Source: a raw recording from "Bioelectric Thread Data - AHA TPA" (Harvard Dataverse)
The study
The authors seed fibrin threads with human iPSC-derived cardiomyocytes, meant to carry excitation between pieces of heart tissue. This set was collected to compare threads made with different cell density, purity and maturation protocols.

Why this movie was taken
It is one of several repeated trials on one thread, paced or unpaced, so not an independent sample. Cells are WTC-GCaMP6f cardiomyocytes with 5% cardiac fibroblasts, in RPMI/B27 (inferred from file names). Four panels show one field; channel identities are inferred. Top: voltage-dye camera (di-4-ANEPPS), raw left, -dF/F right (0-2%); motion and vibration dominate, so it is not a reliable voltage readout. Bottom: GCaMP6f, raw left, dF/F right (0-31.8%), brighter for higher calcium. Colour runs black-purple-orange-pale yellow, against a running baseline (2 s top, 4 s bottom), lightly smoothed and damped in dim areas. Pacing site logged as "top right"; four pulses at about 0.29, 2.29, 4.29 and 6.29 s. A stimulus does not imply a response. 409 frames of 20 ms, each averaged from 1 ms frames, 0-8.18 s; 60 µm per camera pixel, enlarged 2x. Motion is uncorrected: edge flicker may be movement, and glow beside tissue scattered light. Use of a contraction blocker is not recorded.

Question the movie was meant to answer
Does calcium in the thread change during 0.5 Hz pacing, when relative to the pulses, and where?

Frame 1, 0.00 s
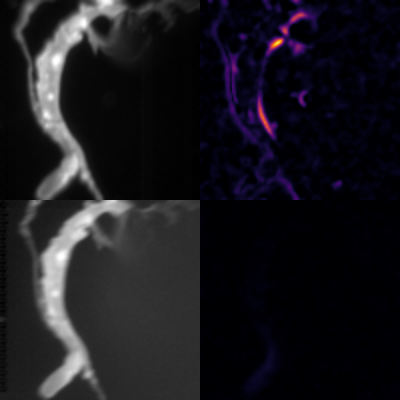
The thread is a fibrin scaffold carrying human iPSC-derived cardiomyocytes and a few cardiac fibroblasts, curving from the logged pacing end to a fork with a short thick stub and a thin strand; another thin strand runs alongside. In coupled cardiomyocytes generally, a depolarised cell passes current through gap junctions to its neighbours, and each action potential opens L-type calcium channels. The entering calcium triggers release from the sarcoplasmic reticulum, the myofilaments contract, and SERCA and sodium-calcium exchange then clear the cytosol. GCaMP6f reports that rise and fall, lagging the true calcium somewhat. Pacing every 2 s will test whether these cells respond to each pulse, and whether calcium rises along the whole thread or only near the electrode.

No pulse has yet been given, and the cardiomyocytes sit close to their calcium baseline: GCaMP6f dF/F is almost dark along the thread, although its resting fluorescence shows tissue throughout. A very faint elevation at the fork and stub may be the tail of an earlier, perhaps spontaneous, transient, or only a small baseline offset; one frame cannot tell. The stronger voltage-dye signal hugs the thread's edges, as slight displacement would produce, so I do not read it as depolarisation.

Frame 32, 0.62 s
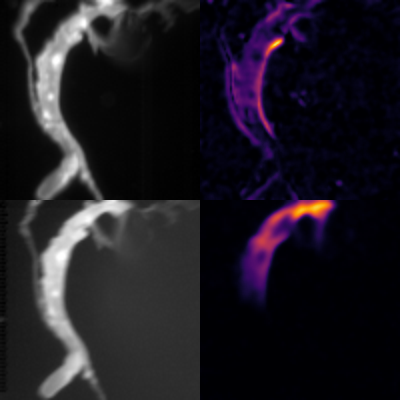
The cardiomyocytes respond to the first pulse with a calcium transient that travels along the thread. GCaMP6f starts to rise at the logged pacing end within about 0.05 s of the 0.29 s stimulus, is strong there by 0.42 s, then advances through the upper curve to mid-thread by 0.62 s. The cells nearest the electrode keep brightening meanwhile, while the fork and stub remain dark.

The front covers roughly 2.5 mm per 0.1 s. That is far too fast for calcium diffusing or waving from cell to cell, so electrical spread through gap junctions is the likely carrier, with each newly excited region triggering its own calcium release. The graded brightness therefore probably reflects activation time more than response strength.

A diffuse voltage-dye rise also spreads through the thread's interior, its half-rise about 0.1 s ahead of calcium's. This could include depolarisation. Motion could contribute, but light leaking from the brightening GCaMP6f could not, because it would push this inverted signal down. The faint fork signal faded by about 0.3 s, favouring an earlier transient's tail over a fixed offset.

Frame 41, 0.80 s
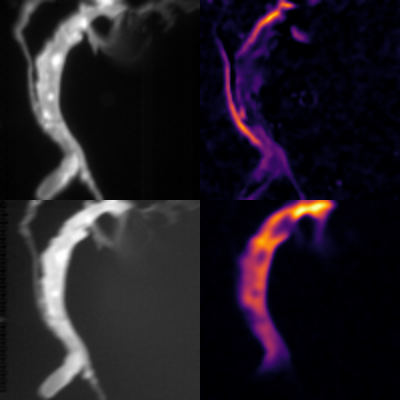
The calcium transient has now travelled the length of the main thread, reaching the fork about 0.5 s after the pulse and just entering the base of the stub. Its front covered roughly 4–5 mm in 0.18 s, about 2.5 cm/s, so the cardiomyocytes appear electrically coupled along this stretch. Cells across the centre of the segment just above the fork activate about 0.04 s late while the inner margin carries the front on, so conduction is uneven there but does not fail. This is slow beside the 46 cm/s of adult human ventricle, or the 25 cm/s of well-matured human stem-cell patches [PMC5705709], plausibly reflecting sparse gap junctions and weak sodium current, though neither is tested here.

Behind the front, GCaMP6f is still rising and no region has begun to decay. Such a long rise suits immature cells with few T-tubules, where inner release sites lag [PMC10060306], but indicator kinetics also lengthen it. Two spots with high resting fluorescence stay dim in dF/F, probably dense clumps or poorly responding cells.

The voltage-dye edge signal shifts from the inner margin to the outer side and companion strand, which shows no clear calcium rise: this fits movement, perhaps contraction. A faint interior signal reaches the fork and stub, again ahead of calcium and still ambiguous.

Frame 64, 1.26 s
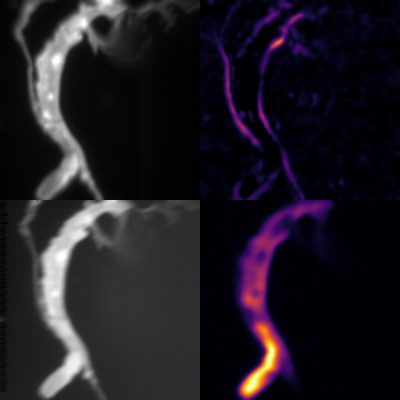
The cardiomyocytes at the pacing end have switched from releasing calcium to clearing it, while the transient finishes its run into the stub. GCaMP6f starts to fall near the electrode from about 0.9 s and in mid-thread from roughly 1.0 s. The fork and stub fill by about 0.96 s, keep brightening to around 1.2 s, and are still near their peak. Recovery therefore follows the order of activation, as expected if each region repolarises in turn and SERCA and sodium-calcium exchange lower its calcium, though neither is measured here.

Mid-thread cells peak well below both ends, so my earlier reading of brightness as mainly activation time was incomplete: response size, cardiomyocyte content or non-responding fluorescence must also differ. The two dim spots persist.

The voltage-dye interior signal fades mid-thread and then distally after only about 0.2–0.3 s, while calcium there is still rising. Action potentials in human stem-cell patches last about 0.42–0.47 s [PMC5705709], so contraction or leaking GCaMP6f light may be cutting the signal short and I do not read this as repolarisation. By 1.26 s the edge signal reappears on the inner margin, suggesting the thread is moving back, perhaps relaxing.

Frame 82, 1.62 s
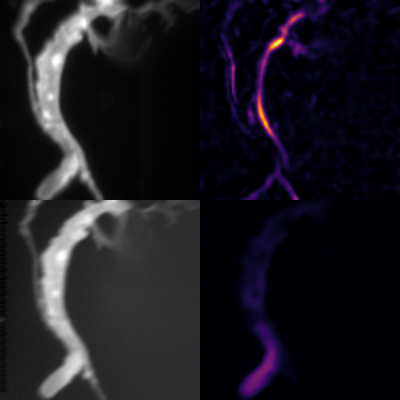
The cardiomyocytes are now clearing calcium along the whole thread, and the region activated last is still the furthest from rest. GCaMP6f dF/F falls smoothly to near baseline at the pacing end and to about 15% of its peak in mid-thread by 1.62 s. The fork and stub lose nearly three-quarters of their signal but remain clearly elevated, having peaked later and higher. The signal halves in roughly 0.15–0.2 s, compatible with SERCA reuptake plus sodium-calcium exchange, though GCaMP6f's own unbinding slows the apparent decay.

No region rises again, so this pulse has so far produced one transient, without a visible extra beat or returning wave. At this pace, most of the thread should be at rest before the 2.29 s pulse.

The voltage-dye edge signal swings to the outer margin around 1.44–1.50 s and back to the inner one by 1.62 s, while calcium only declines. That brief swing looks like vibration riding on the thread's slower return to its resting position.

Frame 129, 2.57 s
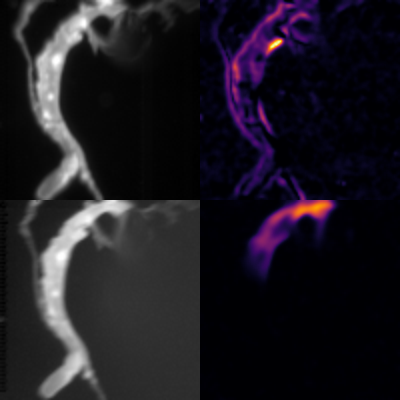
The cardiomyocytes have finished clearing calcium from the first beat and are now answering the second pulse. GCaMP6f fades last in the fork and stub, with a trace at 2.09 s and essentially nothing by 2.25 s, so the cells reach their calcium baseline just before the 2.29 s stimulus. A comparably faint fork signal at the start fits the tail of a beat roughly 1.7 s earlier, as expected if pacing was already under way.

The new transient appears at the pacing end by 2.41 s and advances through the upper curve by 2.57 s, covering roughly 4 mm at about 2.5 cm/s. The start site, delay and speed resemble the first response, suggesting excitability has recovered and conduction follows the same route.

The voltage-dye edges flicker even while calcium is resting, supporting vibration. A diffuse interior rise nevertheless recurs after the pulse, moving with the front and ahead of local calcium, making a tissue-linked component more plausible, though contraction remains possible.

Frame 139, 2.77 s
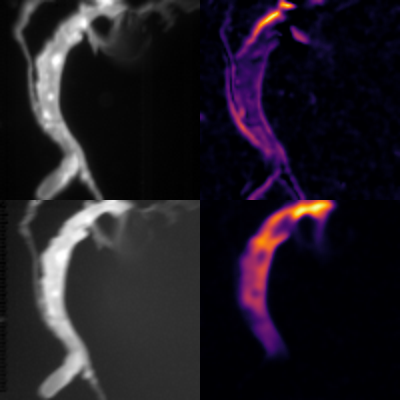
The second beat is being conducted down the whole main thread, with cardiomyocytes releasing calcium in the same order as in the first. The GCaMP6f front moves from the upper curve to just short of the fork by 2.77 s, covering about 5 mm in 0.2 s (roughly 2.5–3 cm/s). That is nearly the same place and delay, about 0.5 s after the pulse, as before, so there is no block and no slowing from beat to beat, although cells across the centre of the segment just above the fork again lag by about 0.04 s. Calcium is still rising behind the front, but cells at the pacing end are levelling off near peak.

The two dim spots return, as does a weakly responding patch on the inner side of the upper curve. Their recurrence points to a fixed local property, such as few responsive cardiomyocytes or high non-responding fluorescence; calcium rises around and beyond them, so they do not block propagation.

The stub's faint interior voltage-dye signal at 2.57 s comes well before conduction could reach it and soon gives way to edge signal, so it is probably movement rather than local depolarisation.

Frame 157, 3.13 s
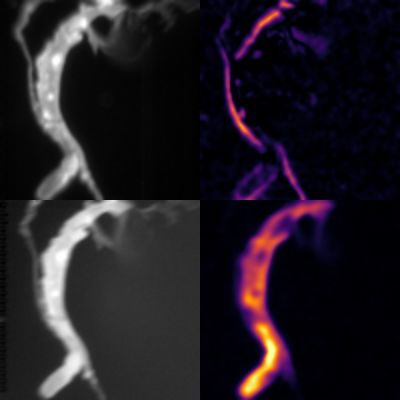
The second beat has reached the end of the stub, and its cardiomyocytes are still raising calcium while cells near the electrode have begun clearing it. GCaMP6f signal enters the stub by about 2.83 s and fills it by 2.95 s, some 0.65 s after the pulse, much as in the first beat. It begins falling at the pacing end around 2.95 s and in mid-thread around 3.07 s, while the fork and stub brighten to their highest levels by 3.13 s.

This repeated order, with the same strong distal response, supports reproducible one-to-one capture and stable calcium handling. A less responsive segment just above the fork does not stop excitation. Faint GCaMP6f at the thin strand's base could be a few responding cells or scattered light.

Diffuse voltage-dye signal fades mid-thread but rises in the stub at 2.83–2.95 s, its half-rise about 0.1 s ahead of calcium's there. That timing fits depolarisation arriving; motion remains possible.

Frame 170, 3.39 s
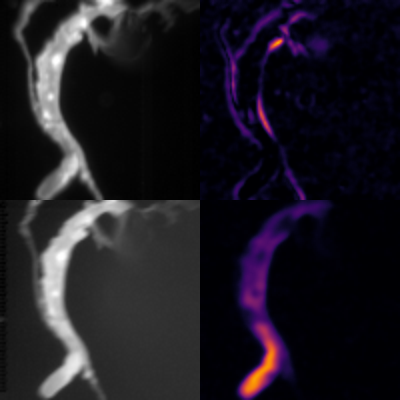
The second beat has now passed into calcium clearance along the whole thread, with the stub's cardiomyocytes again the last to recover. GCaMP6f dF/F falls by more than half in mid-thread over this interval. The fork and stub hold near peak until about 3.25 s and then decline too, the fork's upstream end ahead of the stub. No region rises again, so this pulse has also given a single transient.

The fall begins only about 0.35 s later in the stub than at the pacing end, although calcium arrived there 0.45–0.5 s later, so the distal cells have the shorter transient: about 0.55 s wide at half-height, against 0.7 s. Late activation is probably not the cause, because in unpaced recordings of this thread the pacing end is reached last and its transient is still the longer. A lasting regional difference in action-potential length or calcium handling is more likely.

The stub's diffuse voltage-dye signal thins to an edge by about 3.3 s, as calcium starts to fall. Meanwhile the main thread's edge signal shifts toward the inner margin, so movement is at least as likely as repolarisation.

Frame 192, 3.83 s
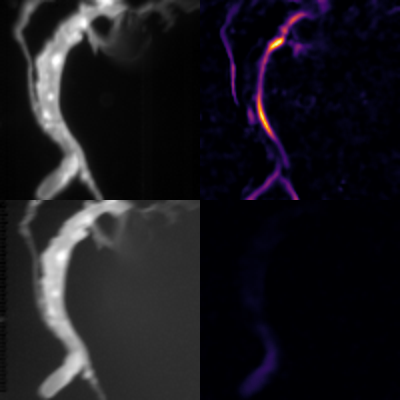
The cardiomyocytes have nearly finished clearing the second beat's calcium, and most of the thread is back near its resting level about 1.5 s after the pulse. GCaMP6f dF/F becomes almost undetectable at the pacing end by about 3.7 s and in mid-thread shortly after, leaving only a faint remnant in the fork and stub by 3.83 s. There the signal halves in roughly 0.15–0.2 s and flattens as it nears baseline, as expected if removal by SERCA and sodium-calcium exchange slows as cytosolic calcium falls. The stub had lost nearly three-quarters of its signal by 3.61 s, the same delay as in the first beat, so clearance is repeating closely. No late calcium rise appears.

The voltage-dye edge signal swings from the inner margin to the outer side and back within about 0.3 s, becoming strong as calcium approaches rest. A swing this quick, unmatched by any calcium change, supports vibration.

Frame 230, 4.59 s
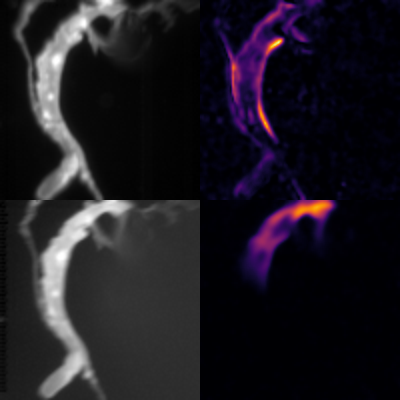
The cardiomyocytes have returned to calcium baseline and are now conducting a third beat. GCaMP6f fades last in the fork and stub, with only a trace at 4.09 s and almost nothing by 4.21 s, so recovery is again complete just before the 4.29 s stimulus. A barely visible rise at the pacing end at 4.33 s becomes clear by 4.47 s. By 4.59 s the front has advanced about 4 mm through the upper curve, at roughly 2.5–3 cm/s, while cells behind it keep brightening. The same site, route and speed indicate continued one-to-one capture, and the weak inner patch recurs.

The main thread's diffuse voltage-dye rise also recurs after the pulse, following the front, consistent with depolarisation, though contraction could still produce part of it. The stub's interior signal appears at 3.95 s with no new beat and again at 4.33 s, too early for conduction to arrive, so these flickers are probably vibration; only a rise timed to the arriving calcium could count as depolarisation there.

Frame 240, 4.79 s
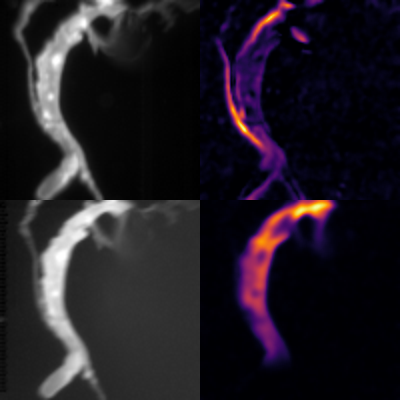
The third beat is being conducted along the main thread, and its cardiomyocytes are raising calcium region by region. The GCaMP6f front advances steadily from the upper curve to the fork, about 5 mm in 0.2 s (roughly 2.5 cm/s). It arrives 0.5 s after the pulse, close to both earlier beats, so one-to-one conduction continues without visible slowing. The stub is still silent. Calcium rises behind the front, while the pacing end is nearing its peak and has not begun to decay.

Between about 4.63 and 4.69 s the front runs slightly ahead along the thread's inner margin, where the signal is also stronger. In the upper curve the inner margin reaches half of its own peak about 0.03–0.05 s before the outer margin, so it is activated earlier rather than just brighter. Excitation probably takes the shorter path around the bend. The two dim spots and weak inner patch recur and again do not block conduction.

The voltage-dye edge signal shifts to the outer side and companion strand, as it did in the first beat, so movement locked to the beat remains possible alongside vibration. The fork's brief interior signal is ambiguous.

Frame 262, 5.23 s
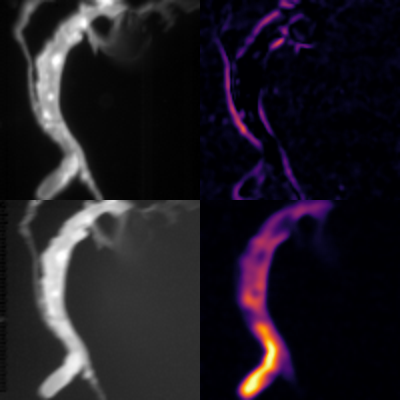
The third beat has reached the end of the stub, and its cardiomyocytes are near peak calcium while cells closer to the electrode clear theirs. GCaMP6f signal enters the stub by 4.87 s and fills it by 4.93 s, about 0.65 s after the pulse, as in the second beat. Decline begins at the pacing end around 4.93–5.01 s and in mid-thread by about 5.09 s, while the fork and stub are again strongest at 5.23 s. A third matching sequence indicates stable one-to-one capture and calcium handling at this pace.

The diffuse voltage-dye signal appears and then fades in conduction order: mid-thread by about 4.93 s, the fork by 5.01 s, then the stub's interior by about 5.15 s. The edge signals barely shift until 5.15 s, so free vibration explains this poorly. The rise fits depolarisation, but half of it is gone within 0.2–0.3 s, before local calcium has peaked, so the fade is weak evidence for repolarisation: contraction or leaking GCaMP6f light could cut it short. The sustained outer-edge signal, weakening as calcium falls, could reflect contraction.

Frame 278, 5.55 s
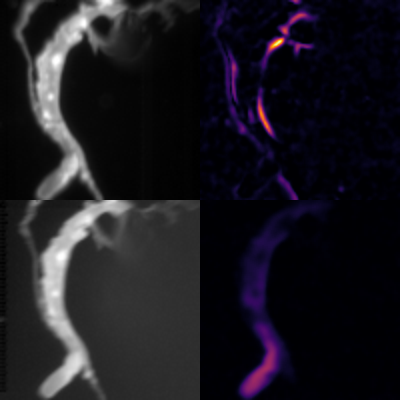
The third beat has moved fully into calcium clearance, with cardiomyocytes in the stub again the last to recover. GCaMP6f dF/F in the main thread, already falling at 5.23 s, drops by more than half and is faint by 5.55 s. The fork and stub fall from near peak to somewhat under half in about 0.3 s, with the segment just above the fork slightly ahead. This smooth decline fits SERCA and sodium-calcium exchange outpacing release after repolarisation. No region rises again, so the third pulse has also given a single transient so far.

Weak glow at the thin strand's base fades in step with the fork beside it. Either scattered light or a few coupled responding cells would do that, so the source stays open.

The voltage-dye edge signal leaves the companion strand and builds on the main thread's inner margin about 1 s after the pulse, as in the first two beats. That repetition at a fixed phase suggests mechanical relaxation, although flicker on the outer margin shows vibration on top.

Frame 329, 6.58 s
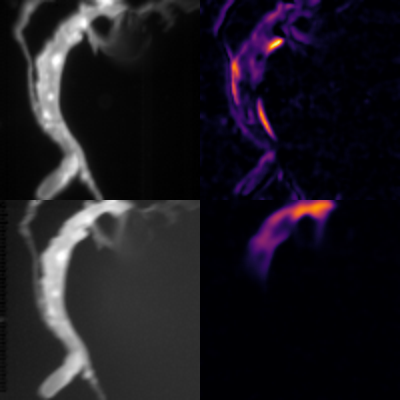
The cardiomyocytes have finished the third beat and started a fourth, one for each pulse given. GCaMP6f dF/F disappears from most of the thread by about 6.05 s, leaving only a trace at the fork. It is essentially gone everywhere by 6.24 s, so clearance is again complete just before the 6.29 s stimulus, and no extra beat occurred between pulses. Calcium rises at the pacing end by 6.42 s, and by 6.58 s the front has advanced about 4 mm further, through the upper curve, at 2.5–3 cm/s. The same delay, route and weak inner patch suggest that excitability recovers fully each cycle, and third-beat peaks within about 3% of the first suggest stored calcium is nearly restored too.

The voltage-dye inner-edge signal stays almost unchanged from 5.73 to 6.42 s, then partly gives way to outer-edge and diffuse interior signal as the beat begins. This fits a relaxed resting position followed by contraction better than free-running vibration, although depolarisation could contribute to the interior rise ahead of calcium. The stub's interior signal is already present before the pulse, so it is not reporting this beat's arrival.

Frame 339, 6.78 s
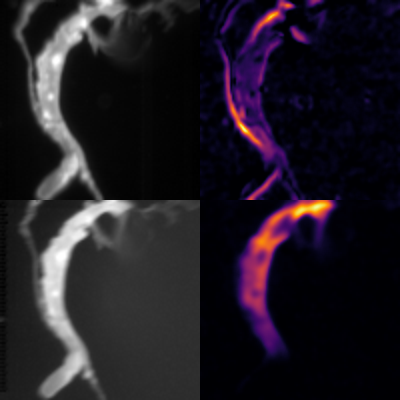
The fourth beat is being conducted down the main thread, and each stretch of cardiomyocytes starts its calcium release as excitation arrives. The GCaMP6f front moves from the upper curve to just at the fork, about 5 mm in 0.2 s (roughly 2.5 cm/s), about 0.5 s after the pulse. Four beats with matching progress argue against accumulating conduction delay at this pace. No region is decaying yet, and the pacing end is levelling off near peak.

The front again leads along the inner margin, most clearly at 6.62–6.68 s, so that lead is reproducible, as expected if excitation takes the shorter path round the bend.

Diffuse voltage-dye signal reaches the lower thread ahead of calcium, compatible with depolarisation. The stub's interior signal gives way to an edge from about 6.68 s, while its calcium is still at baseline. Upstream contraction probably pulls the stub passively, which would also explain the similar change in the second beat.

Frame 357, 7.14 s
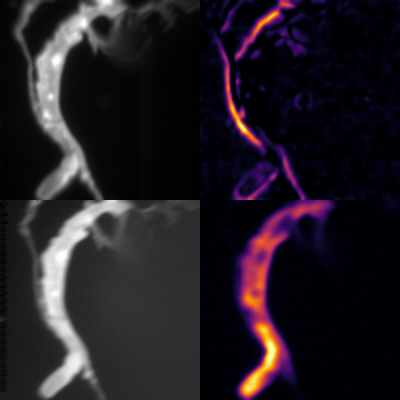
The fourth beat has reached the end of the stub, where cardiomyocytes are near peak calcium while those closer to the electrode are already clearing theirs. GCaMP6f signal enters the stub's base at 6.84 s and fills it by 6.90 s, about 0.6 s after the pulse. Decline starts at the pacing end around 6.96 s and in mid-thread by 7.08–7.14 s, while the fork and stub reach their highest levels. Every pulse has thus produced one full-length transient.

The front crosses the stub at about 2.6 cm/s, no faster than it moved upstream, so the closed end does not visibly speed conduction. The stub only looks quick to fill because its calcium rises higher and more steeply, in about 0.24 s from 10% to 90% of peak, against 0.3 s at the pacing end.

A fresh diffuse voltage-dye rise appears in the stub at 6.84 s, slightly before calcium fills it, as depolarisation would. The diffuse signal then fades in mid-thread by about 6.96 s and at the fork by about 7.05 s, and thins in the stub but is still faintly present at 7.14 s. As in the third beat, this follows conduction order but begins while calcium is still rising, so repolarisation is not shown.

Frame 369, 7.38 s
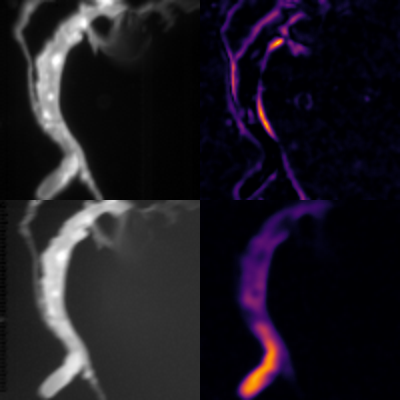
The fourth beat has moved into calcium clearance along the whole thread, while the cardiomyocytes of the fork and stub again lag. GCaMP6f dF/F in the main thread falls by more than half. The fork and stub hold near peak until about 7.22–7.26 s, then lose roughly a quarter to a third by 7.38 s, with the segment just above the fork declining ahead of the stub tip. This is close to the second beat's state at the same delay, and no region rises again, so recovery shows no sign of slowing or of an extra beat.

The voltage-dye edge signal crosses smoothly from outer to inner margin between about 7.18 and 7.30 s, as main-thread calcium drops. A gradual, one-way shift at the same phase of each beat fits mechanical relaxation as calcium leaves the myofilaments, although force is not measured.

Faint interior signal in the stub persists until about 7.26 s and ends as stub calcium starts falling. That is compatible with repolarisation, but the thread is shifting at the same moment.

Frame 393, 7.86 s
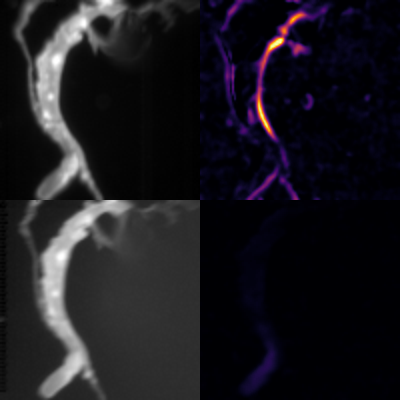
The cardiomyocytes have almost finished clearing the fourth beat's calcium, with only the fork and stub still measurably above rest. GCaMP6f dF/F becomes barely detectable at the pacing end by about 7.7 s and in mid-thread by about 7.8 s. The segment above the fork fades ahead of the stub, which keeps a faint remnant at 7.86 s, much as the second beat did about 1.55 s after its pulse. Signal halves in roughly 0.15–0.2 s in both the main thread and the stub. The stub's late recovery therefore probably reflects its later, higher peak rather than weaker removal by SERCA and sodium-calcium exchange. No region rises again.

The voltage-dye signal stays on the main thread's inner margin, fitting a relaxed position, but outer-edge and companion-strand flicker shows vibration on top. Faint interior signal reappears in the stub at 7.78 s without a new beat, so its disappearance at 7.26 s is only weak evidence for repolarisation.

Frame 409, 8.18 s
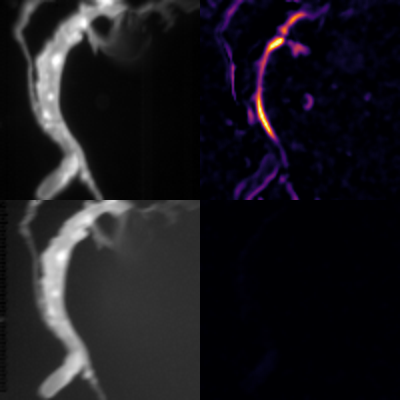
The cardiomyocytes complete the fourth calcium cycle and settle back to rest, about 1.9 s after the pulse. GCaMP6f dF/F is almost absent along the main thread by 8.02 s, and the last remnant in the fork and stub dwindles to a barely visible trace by 8.18 s. The recording ends about 0.1 s before a further pulse would be due at this rhythm, and no extra beat appears.

Each of the four pulses was therefore followed by one calcium transient conducted from the logged pacing end to the stub, with near-complete recovery before the next. This supports one-to-one capture in an electrically continuous tissue, though the running baseline could hide slow drift in resting calcium.

The voltage-dye signal stays on the inner margin, while the companion strand flickers. Broader stub signal emerges at 8.08–8.18 s with calcium near rest, so movement or baseline effects probably contribute, and stub depolarisation and repolarisation remain unproven.

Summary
The thread's cardiomyocytes act as one electrically coupled tissue. Excitation probably spreads from cell to cell through gap junctions, and each region then raises its own calcium, which SERCA and sodium-calcium exchange presumably clear. Before the first pulse, GCaMP6f is near baseline, with a trace at the fork, probably the tail of an earlier beat. After each pulse (0.29, 2.29, 4.29 and 6.29 s), calcium starts to rise at the logged pacing end within about 0.05 s. It travels at roughly 2.5–2.7 cm/s, reaching the fork at about 0.5 s and filling the stub at about 0.6–0.65 s. Clearance begins near the electrode about 0.6–0.7 s after the pulse and in the fork and stub about 0.9–1 s after it. Most of the thread is near rest by 1.5 s and the stub by about 1.9 s. All four beats match closely, with no extra beats. The voltage-dye signal mixes beat-locked movement and vibration with an interior rise that precedes calcium along the thread and is probably depolarisation.

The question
Yes: calcium rises once after every pulse, first at the pacing end, then along the main thread and into the stub. The frames at 2.57, 4.59 and 6.58 s, each 0.28–0.30 s after a pulse, show nearly the same front position, and 0.00 and 8.18 s show near-rest. The companion strand shows no clear response; glow at the thin strand's base may be scattered light or a few cells. Evidence that pacing causes these beats is strong: two unpaced recordings of the same thread each show only one beat in 8.18 s, and it starts just above the fork and runs to the pacing end, the opposite way along the main thread. Repolarisation, and comparison between preparations, remain unanswered.

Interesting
First, the fork and stub reach higher dF/F than mid-thread, and the stub's transient is briefer than the pacing end's, with similar half-decay. The same pattern holds in the unpaced beats, when the pacing end is activated last, so it is a property of the region and not of activation order. The distal cells may release more calcium, or contain less non-responding fluorescence. Ratiometric calcium imaging, caffeine-evoked release and cell-density staining would separate these.

Second, two spots with high resting fluorescence and a weak inner patch respond poorly in every beat without blocking conduction. They could be fibroblast-rich, dead or dense regions. Their persistence is fairly certain, their identity a guess. Troponin, vimentin and viability staining, registered to this map, would test it.

Third, the segment just above the fork responds weakly and its centre activates about 0.04 s late in every paced beat, yet the unpaced beats begin there. Sparse or poorly coupled cells could explain both, since a small pacemaker group fires more easily when its neighbours drain less current. That link is a guess. Connexin-43 and cell-density staining there, and more unpaced recordings, would test it.

